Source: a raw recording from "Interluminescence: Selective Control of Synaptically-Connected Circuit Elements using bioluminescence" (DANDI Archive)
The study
The authors ask whether light made by a luciferase released from presynaptic neurons can act on an opsin in their postsynaptic partners. Somatosensory thalamic neurons projecting to barrel cortex express vesicle-targeted slow-burn Gaussia luciferase (hPOMC1-26-sbGLuc); cortical parvalbumin (PV) interneurons carry an excitatory opsin in one group of three mice and none in the other three.

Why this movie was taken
It is one of the imaging records collected alongside electrode recordings. This is an opsin-positive PV-Cre male, 136 days old, with step-function ChR2 (C128S/D156A) in PV interneurons, under isoflurane. One grey panel shows barrel cortex through a saline-covered craniotomy with an electrode inserted; its signals are not shown. An EMCCD camera recorded without excitation light. Brightness is light emitted as coelenterazine is oxidised, not calcium or voltage; single cells are not resolved. Coelenterazine was infused into the saline well from 38 to 158 s (logged times). The clip is an excerpt, 0 to 596 s, 150 frames about 4 s apart, each averaging four raw frames, binned 2x2 and lightly smoothed, with single-frame specks removed. Contrast is fixed (gamma 0.8); motion is uncorrected. Scale is not recorded; orientation may be rotated or mirrored.

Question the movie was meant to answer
Does light emission from the cortex change around the coelenterazine infusion, and if so when, where and for how long?

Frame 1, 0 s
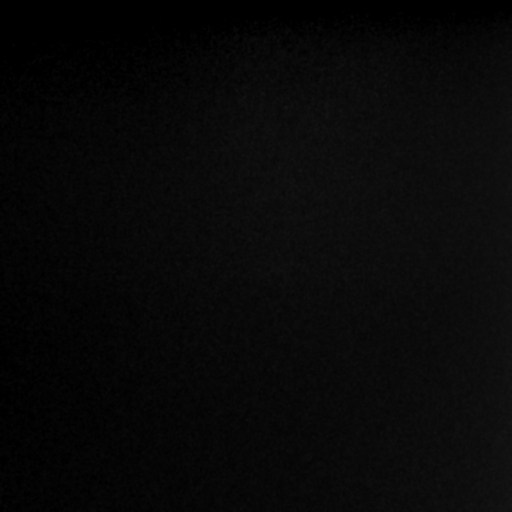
Thalamic relay neurons carry whisker touch signals into barrel cortex, where their axon terminals release glutamate onto excitatory cells and, powerfully, onto PV interneurons, which fire fast and deliver feedforward inhibition. Here those terminals should also carry sbGLuc, sent into secretory vesicles by the hPOMC1-26 sequence, so presynaptic activity could release the enzyme into the synaptic cleft. The luciferase is dark without its substrate; as it oxidises coelenterazine it emits blue light, which could open step-function ChR2 in nearby PV cells. This opsin closes very slowly, so weak light can accumulate into a lasting depolarisation. The experiment will supply coelenterazine through the saline well and ask when and where the cortex glows. Light would report enzyme meeting substrate and oxygen, and would not by itself show release or PV firing.

At present the system is waiting for substrate: infusion is 38 s away, and the cortex is almost black as recorded. Brightening reveals only a grainy, broad gradient with no vessel pattern or discrete source, probably stray light and camera background, although residual substrate or weak autoluminescence cannot be excluded. This is the baseline for any later rise. Darkness says nothing about whether the thalamic axons are active under isoflurane.

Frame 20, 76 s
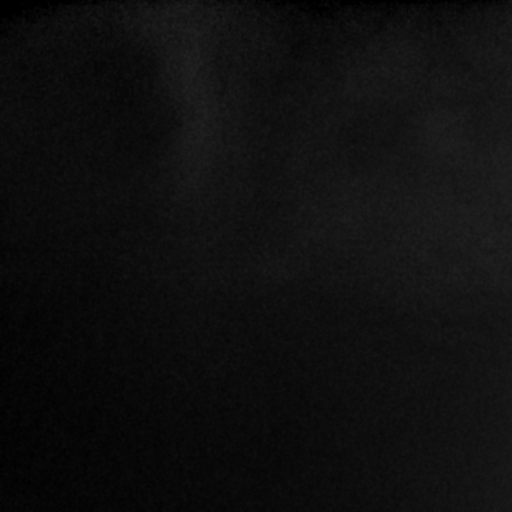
The cortical field has begun to emit light as coelenterazine arrives, probably because substrate is reaching sbGLuc on or near thalamic axons. Emission is still at baseline at 40 s, just after infusion starts; a faint glow appears near one margin by 44 s and spreads over a broad region by 48 s, and a separate narrow band joins it at 52 s. Both are clear by 64 s and strengthen through 76 s. That delay of about 6 to 10 s, with the staggered start, fits filling of the well, mixing and entry into superficial tissue.

The glow is uneven: the narrow band lies beside a dark area, and the broader patchy region surrounds a dark gap, while the half of the field farther from them changes little. Uneven substrate delivery or enzyme density could produce this, as could blood absorbing blue light, the electrode's shadow, or fluid and bone edges. Coelenterazine also oxidises without enzyme, so some light may come from the well itself. Because substrate is still being added, the rise cannot be read as increased vesicle release. Any light reaching PV cells could begin opening their step-function channels, but that is not visible here.

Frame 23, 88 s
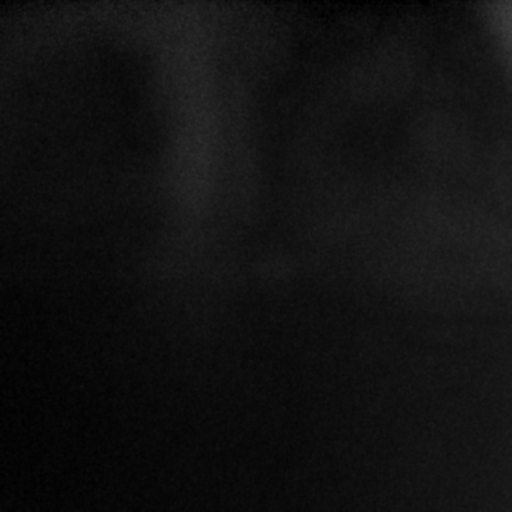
Coelenterazine is still being supplied, and light output is now rising in particular places rather than across the whole cortex. The narrow band widens and lengthens from 76 to 84 s, then brightens most sharply by 88 s, encroaching on the dark area beside it. The broader patchy region hardly changes, so substrate supply is probably increasing unevenly.

A second, much stronger emitter appears at the field edge beyond the patchy region: faint at 84 s, it is the brightest thing in view by 88 s. Its abrupt arrival suggests substrate-rich fluid reaching sbGLuc there, perhaps including enzyme already secreted into the well. Enzyme-free oxidation or light scattered at the craniotomy edge could also contribute.

The band's changing outline within seconds weakens a reading of it as a fixed map of enzyme-rich axons and favours moving fluid, although tissue emission may lie beneath. A synchronous burst of thalamic release would not readily explain such staggered, local rises.

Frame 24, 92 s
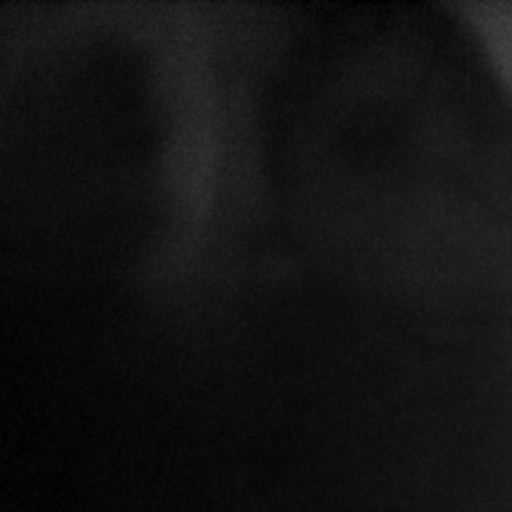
Coelenterazine oxidation is still accelerating locally, with supply continuing, so light output has not yet reached a limit set by enzyme or substrate. Between 88 and 92 s the emitter at the field edge brightens a little and spreads inward behind an oblique border, with a dark strip between it and the patchy region. The border itself advances, by about a twentieth of the field width in 4 s, which fits a moving front of glowing fluid better than a fixed craniotomy rim or a boundary between groups of thalamic axons.

The narrow band also brightens along its length and its far end becomes clearer, while the dark areas flanking it persist. The patchy region gains little, and the opposite half of the field stays near baseline. The dark gaps could be fixed absorbers or obstructions, such as blood, bone or the electrode, or simply fluid that substrate has not yet reached; two frames cannot tell these apart. Some sbGLuc light from superficial axons probably contributes, but nothing here separates it from light made in the well, or shows altered release or PV activation.

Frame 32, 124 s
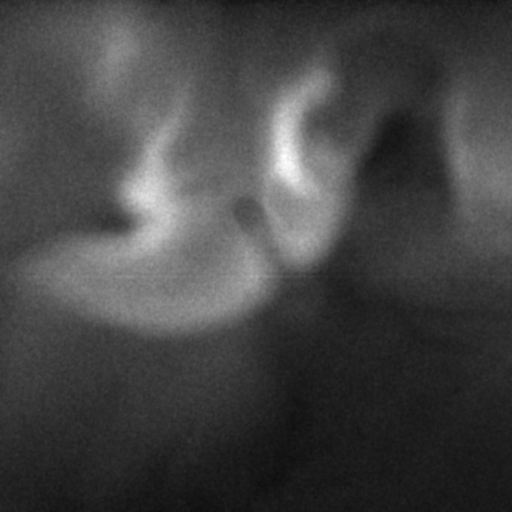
Coelenterazine-laden fluid is now streaming through the well, and most of the light follows that flow rather than a fixed map of thalamic axons. Output starts to climb at 96 s, takes its sharpest step by 100 s and has doubled by 104 s. From 108 to 120 s two rounded lobes advance into darker fluid, and by 124 s the brighter one curls into the dark dome beside it. The dome's borders have been closing in since 96 s, so it is probably a pocket of fluid not yet mixed rather than an obstruction.

The brightest emission forms thin, folding seams and lobe edges, as expected where substrate meets sbGLuc already secreted into the saline. Enzyme-free oxidation could contribute. A small dark spot between the lobes stays put from 112 s, perhaps a real obstacle.

The far half of the field also brightens faintly, as spreading substrate, scatter or diffuse cortical emission would produce. Axonal release and PV activation remain unresolved beneath this glow.

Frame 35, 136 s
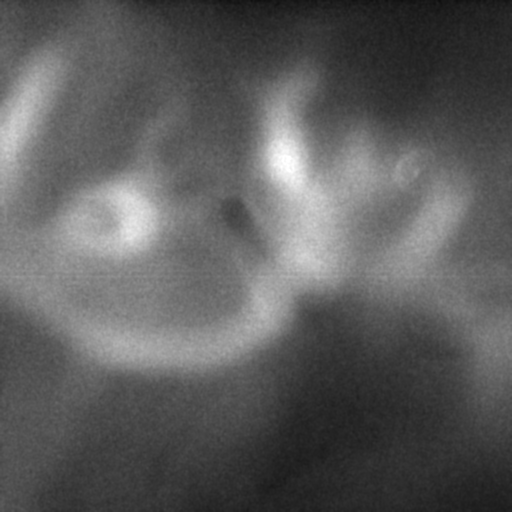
Mixing in the well is carrying substrate into the last dark pocket, and light output keeps spreading while infusion continues. The dome is still dark and edged by glowing seams at 128 s, but luminous fluid has filled it by 132 s and is drawn into new streaks by 136 s. This supports the unmixed-fluid reading. On the other side, the dark notch is wrapped into a closed ring, as a small eddy would do.

The broad lobe keeps advancing toward the far half, now with a rim brighter than its interior. That probably marks a reaction front, where incoming coelenterazine meets secreted sbGLuc; behind it, the fluid may hold too little enzyme or partly spent reagents.

One intense spot stays almost in place while its surroundings are rearranged. It could be a steady meeting point of flows, the inlet, or an enzyme-rich patch of cortex, and the images cannot separate these. The far corner remains dim, and axonal release is still unresolved.

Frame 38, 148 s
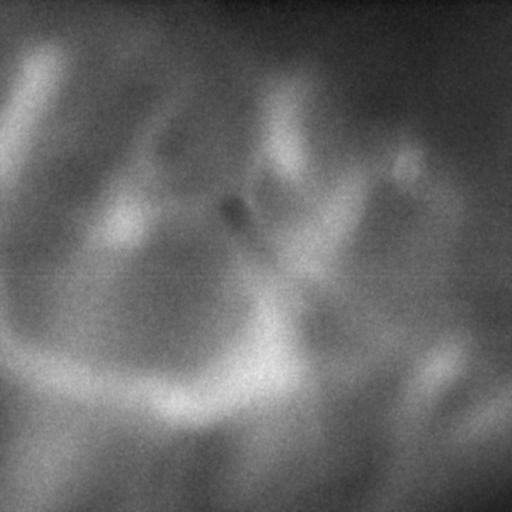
The reaction front is sweeping further across the well and is now the main light source, probably because incoming coelenterazine keeps meeting fluid that still holds secreted sbGLuc. The front moves steadily toward the far half from 136 to 148 s, and brightens and thickens at its leading corner while the fluid behind it dims. That pairing supports a front with spent reagents or little enzyme behind it, although layers of fluid at different depths could look similar.

Older sites fade although infusion continues. The eddy's dark centre fills by 140 s, and the remaining glow then weakens. The intense stationary spot also dims, which argues against a constant emitter but not against enzyme-rich cortex whose substrate supply has changed.

New streaks and diffuse light reach the far half by 148 s, so substrate is spreading there. The small dark spot stays fixed amid this flow, strengthening the case for a real obstacle. Any steadier light from thalamic axons remains hidden, and PV responses are not reported.

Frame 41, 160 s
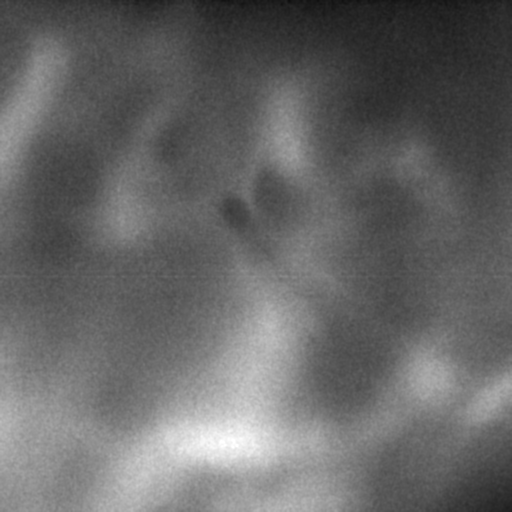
Light production is moving into the far half of the well and fading behind it, as expected if coelenterazine and secreted sbGLuc keep meeting at an advancing boundary. From 148 to 160 s the front travels steadily away from the small dark spot; its flank breaks into diffuse glow while its middle gathers into a compact, very bright bar. A streak at the far edge also strengthens, so local decline and local gain occur together, which a uniform change in thalamic release would not readily explain.

Several older patches, including the formerly intense spot, dim almost in place rather than drifting. That would fit slower fluid near the surface or some tissue-bound emission, with local substrate running down. The fading begins before infusion ends at 158 s, so the stop did not cause it, and one later frame is too little to show its effect.

As the surrounding glow falls, a second dark patch stands out beside the fixed spot, possibly part of the electrode or an absorbing vessel.

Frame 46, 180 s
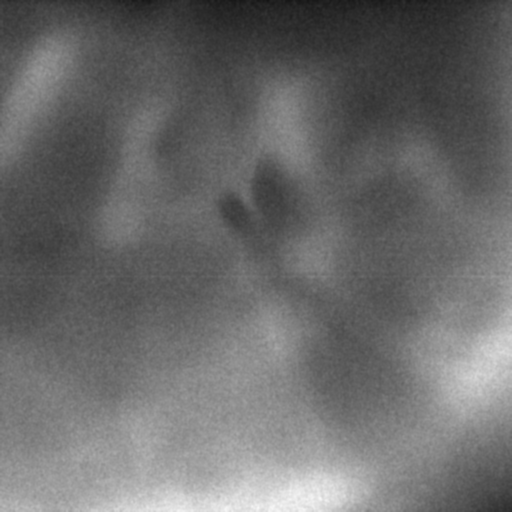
Coelenterazine oxidation continues for at least 22 s after the infusion stops, and total light output even creeps up by about 5% from 160 to 180 s, so substrate already in the well and tissue still sustains the light. Residual motion keeps redistributing it: from 160 to 172 s the bright bar moves toward the far edge and breaks up, and a compact flare peaks there at 172 s. By 180 s the band behind it has blurred into diffuse glow, as mixing would smooth the reaction front. The neighbouring spot and edge streak merge into a larger, brighter patch, and from about 168 s a new faint glow enters along the margin beyond it, probably more substrate-rich fluid drifting into view.

Nearer the two dark spots, several patches hold their places and fade only slightly. They are now better candidates for sbGLuc on superficial axons, although still fluid could look similar. The spots sharpen and a dark diagonal line continues from them, probably an absorbing vessel or the electrode shaft silhouetted against light from beneath or beside it. Neither axonal release nor PV activation can be read from this.

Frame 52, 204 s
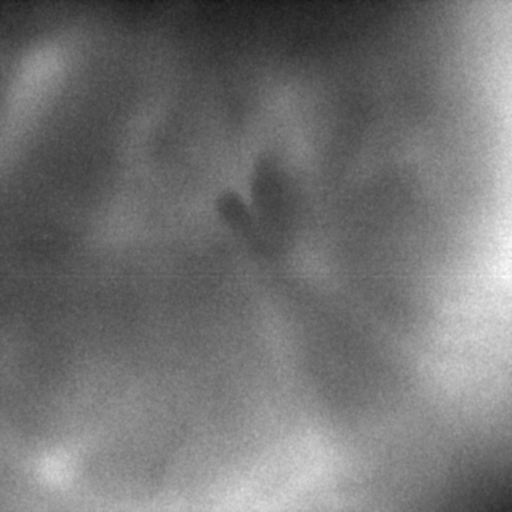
Light output is still rising 46 s after the infusion ended, by about 11% across the field from 180 to 204 s, so remaining coelenterazine continues to meet active enzyme while its supply is being rearranged slowly. Most of the gain is a diffuse glow along the field margin beyond the arched patch: already building since about 168 s, it steepens from 188 s and spreads inward through 204 s, while the bright band on the adjacent margin recedes and breaks up. A compact spot also emerges near that band's far end by 192 s and brightens to 204 s. Opposite trends within the same 24 s favour drifting substrate-rich fluid over a uniform change in thalamic release.

The patches around the dark spots stay in place but dim and lose their outlines, and the arch merges into the advancing glow. The dark spots remain well defined, so defocus is unlikely; diffusion in still fluid, or glow overlying tissue emission, would explain it. This softening somewhat weakens their case as enzyme-rich axons. The fixed dark spots still fit absorbers or the electrode.

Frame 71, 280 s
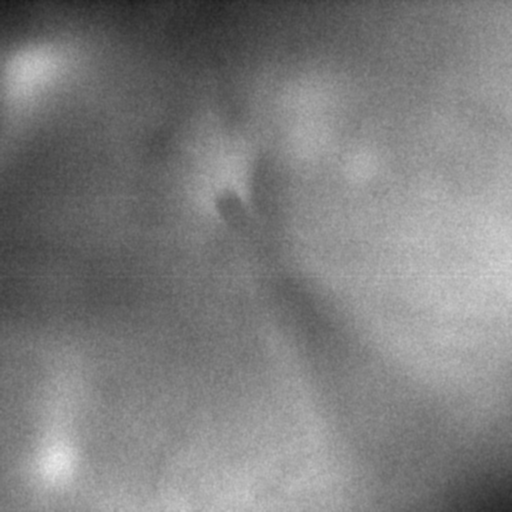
Total light output peaks at about 256 s, nearly 100 s after the infusion ended, and then begins to turn down, so mixing keeps bringing stored substrate to active enzyme long after delivery stops. The bright margin fades from about 216 s as its glow spreads inward into a broad, even haze by 256 s, as expected if substrate-rich fluid is mixing and being consumed.

Against that haze, a small round spot emerges by about 228-240 s, strengthens until about 260-270 s and then holds its output while the haze falls. A patch beside the smaller dark spot brightens from about 256 s and is still gaining at 280 s. Their steady position and slow gain fit coelenterazine diffusing into superficial cortex and reaching sbGLuc on axons, or enzyme leaking from tissue, perhaps around the electrode. Nearly still fluid remains possible. Two compact emitters at the opposite margin also persist and brighten.

Older patches on that side vanish, so they were probably not lasting axonal sources. The smaller dark spot and a straight strip running from it stay sharp, favouring the electrode and its shadow; the larger spot pales and narrows, as an absorber veiled by overlying glow or a pocket of dim fluid would.

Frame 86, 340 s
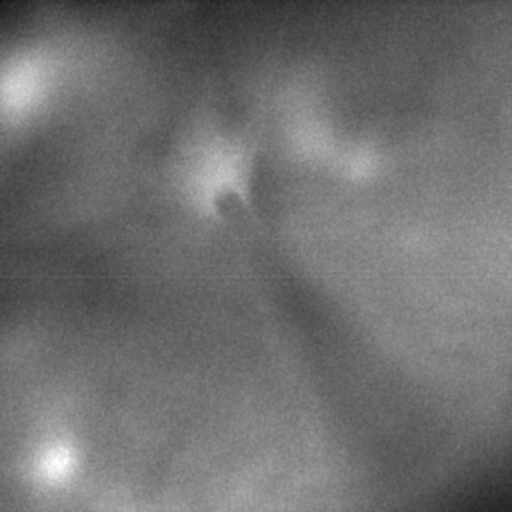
Light production is becoming concentrated in a few local sources three minutes after the infusion ended, while the substrate pool feeding the broad glow probably runs down. The haze dims gradually from 280 to 340 s, yet the patch at the dark spot brightens in place by about a fifth and the small round spot persists. Opposite trends argue against uniform substrate loss and strengthen the case for enzyme fixed in, or leaking from, superficial cortex. If the dark spot is the electrode's entry point, insertion may have opened a path for substrate or released sbGLuc from damaged axons.

The two compact emitters at the opposite margin now behave differently. One stays put and brightens as its tail fades, suggesting a local supply of enzyme; the other slides slowly along the edge, favouring fluid. The patch near the round spot also stretches toward it, so slow flow persists.

The straight strip stays about a fifth darker than its dimmer flank even as the haze fades, so it blocks a steady share of the light, as a shaft silhouetted against that glow would. Synaptic release and PV activation remain unresolved.

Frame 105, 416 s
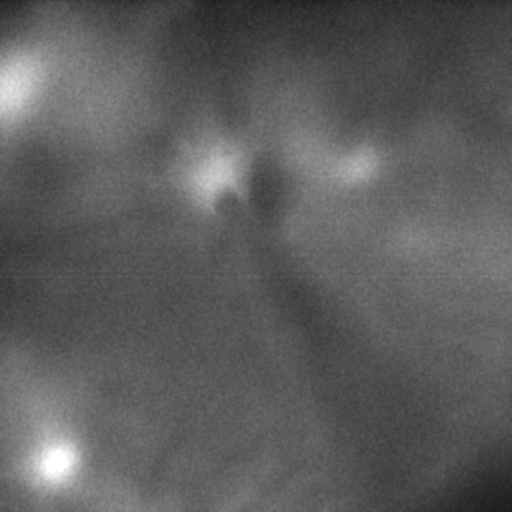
Light-producing chemistry is still running more than four minutes after the infusion ended, but the shared glow is running down while a few sites hold or gain. The broad haze dims steadily from 340 to 416 s, as expected if dissolved coelenterazine is being consumed or diluted. The stationary emitter at the margin brightens against that decline, and the patch at the electrode's presumed entry point gains a little, by under a tenth, so both probably have locally concentrated enzyme or retained substrate. The bridge toward the small round spot fades and leaves the spot isolated, suggesting the bridge was fluid and the spot a longer-lived source, perhaps tissue. The other marginal emitter keeps drifting outward, still favouring fluid.

The larger dark spot returns in place from about 392 s, which favours a fixed absorber, such as a vessel or blood, that had been veiled by overlying glow, though a pocket of dim fluid could look the same. Such persistent sites do not establish ongoing synaptic release or PV activation.

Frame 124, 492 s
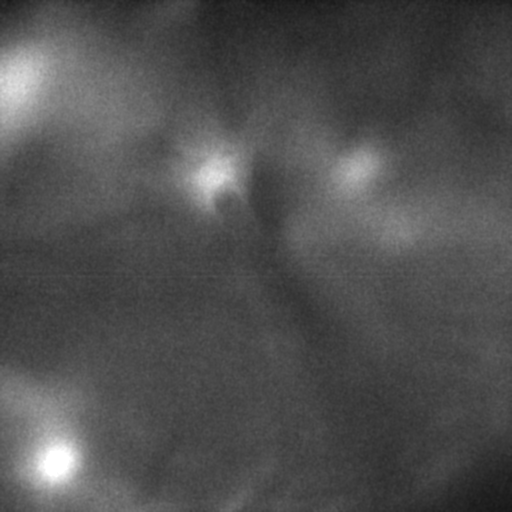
More than five and a half minutes after infusion ended, coelenterazine oxidation continues at the same few sites while the shared pool runs down. The broad haze dims slowly from 416 to 492 s, but the patch at the electrode's presumed entry point brightens slightly in place and the small round spot persists, broadening a little. Their independence from the haze strengthens the case for enzyme anchored in, or leaking from, superficial cortex, possibly from axons damaged by insertion.

The stationary marginal emitter also stays bright, and the faint plume joined to it swings round and fills out. A fixed point shedding enzyme or substrate into slow fluid would look like this. The other marginal emitter stops drifting outward and broadens inward, so its motion no longer clearly marks it as free fluid.

Beyond the round spot, a diffuse patch strengthens from about 456 s and shifts toward it, so slow redistribution continues. Nothing here distinguishes leakage from synaptic release, or reports PV activation.

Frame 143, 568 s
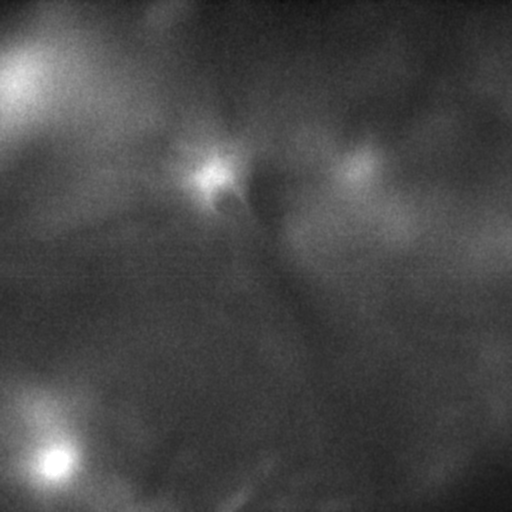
Nearly seven minutes after infusion ended, coelenterazine oxidation still keeps the field above its near-black baseline, so neither substrate nor active enzyme is exhausted. The broad haze dims a little further from 492 to 568 s, while the patch at the electrode's presumed entry point still gains slightly in place. This continues to favour enzyme retained in, or leaking from, superficial cortex. The small round spot also stays put but weakens by about 15%, so its output is less independent of the shared pool than the entry-point patch's.

Slow fluid movement persists around these sites. The diffuse patch beyond the round spot briefly forms a clearer bridge to it by about 516 s, then fades, while a separate glow slides out toward the margin from 528 s. The plume at the bright stationary emitter keeps swinging round its fixed base, as leakage into drifting saline would look. This long tail probably reflects slow substrate loss; it does not show sustained synaptic release or PV activation.

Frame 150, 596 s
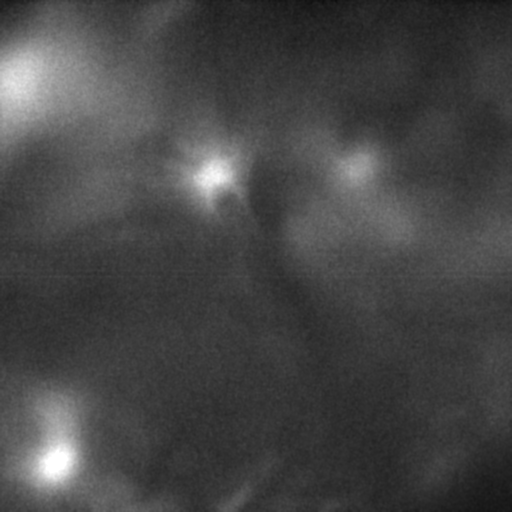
Light-making chemistry is still running down slowly, more than seven minutes after the infusion ended: total output falls by about 3% from 568 to 596 s, a gentler decline than in the minutes before. Against it, the patch at the electrode's presumed entry point and the small round spot keep their places and each gain about 5%, so the spot's earlier weakening does not continue. The clearest change in shape is at the stationary marginal emitter, whose plume swings gradually upright and narrows while its base stays fixed, again fitting enzyme or substrate shed into drifting saline.

Over the whole clip, emission appears by 44 to 48 s, about 6 to 10 s after infusion starts, spreads as moving fronts, keeps rising to a peak near 256 s, then contracts toward a few lasting sites and is still at nearly half its peak at 596 s. That timing shows dependence on substrate delivery and on slow mixing afterwards. Tissue-bound sbGLuc probably contributes at the fixed sites, but synaptic release and any step-function opsin response in PV cells would need the electrode data and controls.

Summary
Thalamic axons in barrel cortex should release sbGLuc from vesicles. The enzyme emits light when it oxidises coelenterazine, and that light could open step-function ChR2 in PV interneurons. Before substrate arrived, the field was nearly black (0 to 40 s). Emission appeared near one margin by 44 to 48 s, and a narrow band joined it at 52 s. Between about 96 and 180 s it was dominated by curling lobes and seams, then by a bright-rimmed front sweeping into the far half. Glowing fluid filled a dark pocket by 132 s, so much of this light probably came from substrate mixing with enzyme in the saline.

Infusion ended at 158 s, but total light kept rising, mostly as a glow entering from one margin, and peaked near 256 s as a broad haze, which then dimmed slowly. Local sources outlasted it: a patch at the electrode's presumed entry point, a small round spot and two emitters at one margin. All still shone at 596 s. Enzyme in or leaking from superficial cortex probably contributes to them.

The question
Partly. Light output clearly changes around the infusion: absent at 0 and 40 s, faint from 44 to 48 s (about 6 to 10 s after onset), strong and mobile from about 100 to 180 s, greatest near 256 s (about 98 s after infusion ended), and still 46% of that peak at 596 s, 438 s after the end. It is spatially uneven, moving from early lobes (124 s) to far-half fronts (148 to 180 s), then settling into a few fixed sites (340 to 596 s).

The movie does not show how much of this comes from cortex. Moving fluid dominates early, and even fixed sites could be leaks. Four other recordings of the dataset, three of them from opsin-negative mice, also pass from moving glow to fixed bright sites, and three of the four peak after the logged infusion, so this pattern does not depend on the opsin. Late in those recordings dark branching vessels cross the glow, which supports a cortical share. All these mice carry luciferase, so enzyme-free light is not controlled here; elsewhere, mice without luciferase gave about 15 times less light after intravenous h-coelenterazine (PMC12175009). Nothing here separates synaptic release from substrate delivery, and PV responses are not visible.

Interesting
1. The patch at the electrode's presumed entry point brightens by almost 40% while the haze fades (340 to 596 s). Another opsin-positive mouse also has a bright patch at the tip of a dark shaft. Insertion may have damaged axons, releasing sbGLuc or admitting substrate. The rise is clear; the cause is a guess. Repeat without an electrode or with it moved, and check histology for injury.

2. The front's rim outshines the fluid behind it (136 to 148 s). Enzyme may already have accumulated in the saline, with reagents spent behind the front. I am moderately confident. Assay well fluid for luciferase before infusion, replace the saline first, and infuse a luciferase-negative mouse.

3. One marginal emitter stays fixed while its plume swings (492 to 596 s), as a point source shedding enzyme or trapped substrate into drifting saline would. The fixed base is clear, though its centre is too bright for the display to show its true output; its identity, perhaps a torn tissue edge, is not. Rinse the well, reapply substrate, and register the site to an anatomical image.

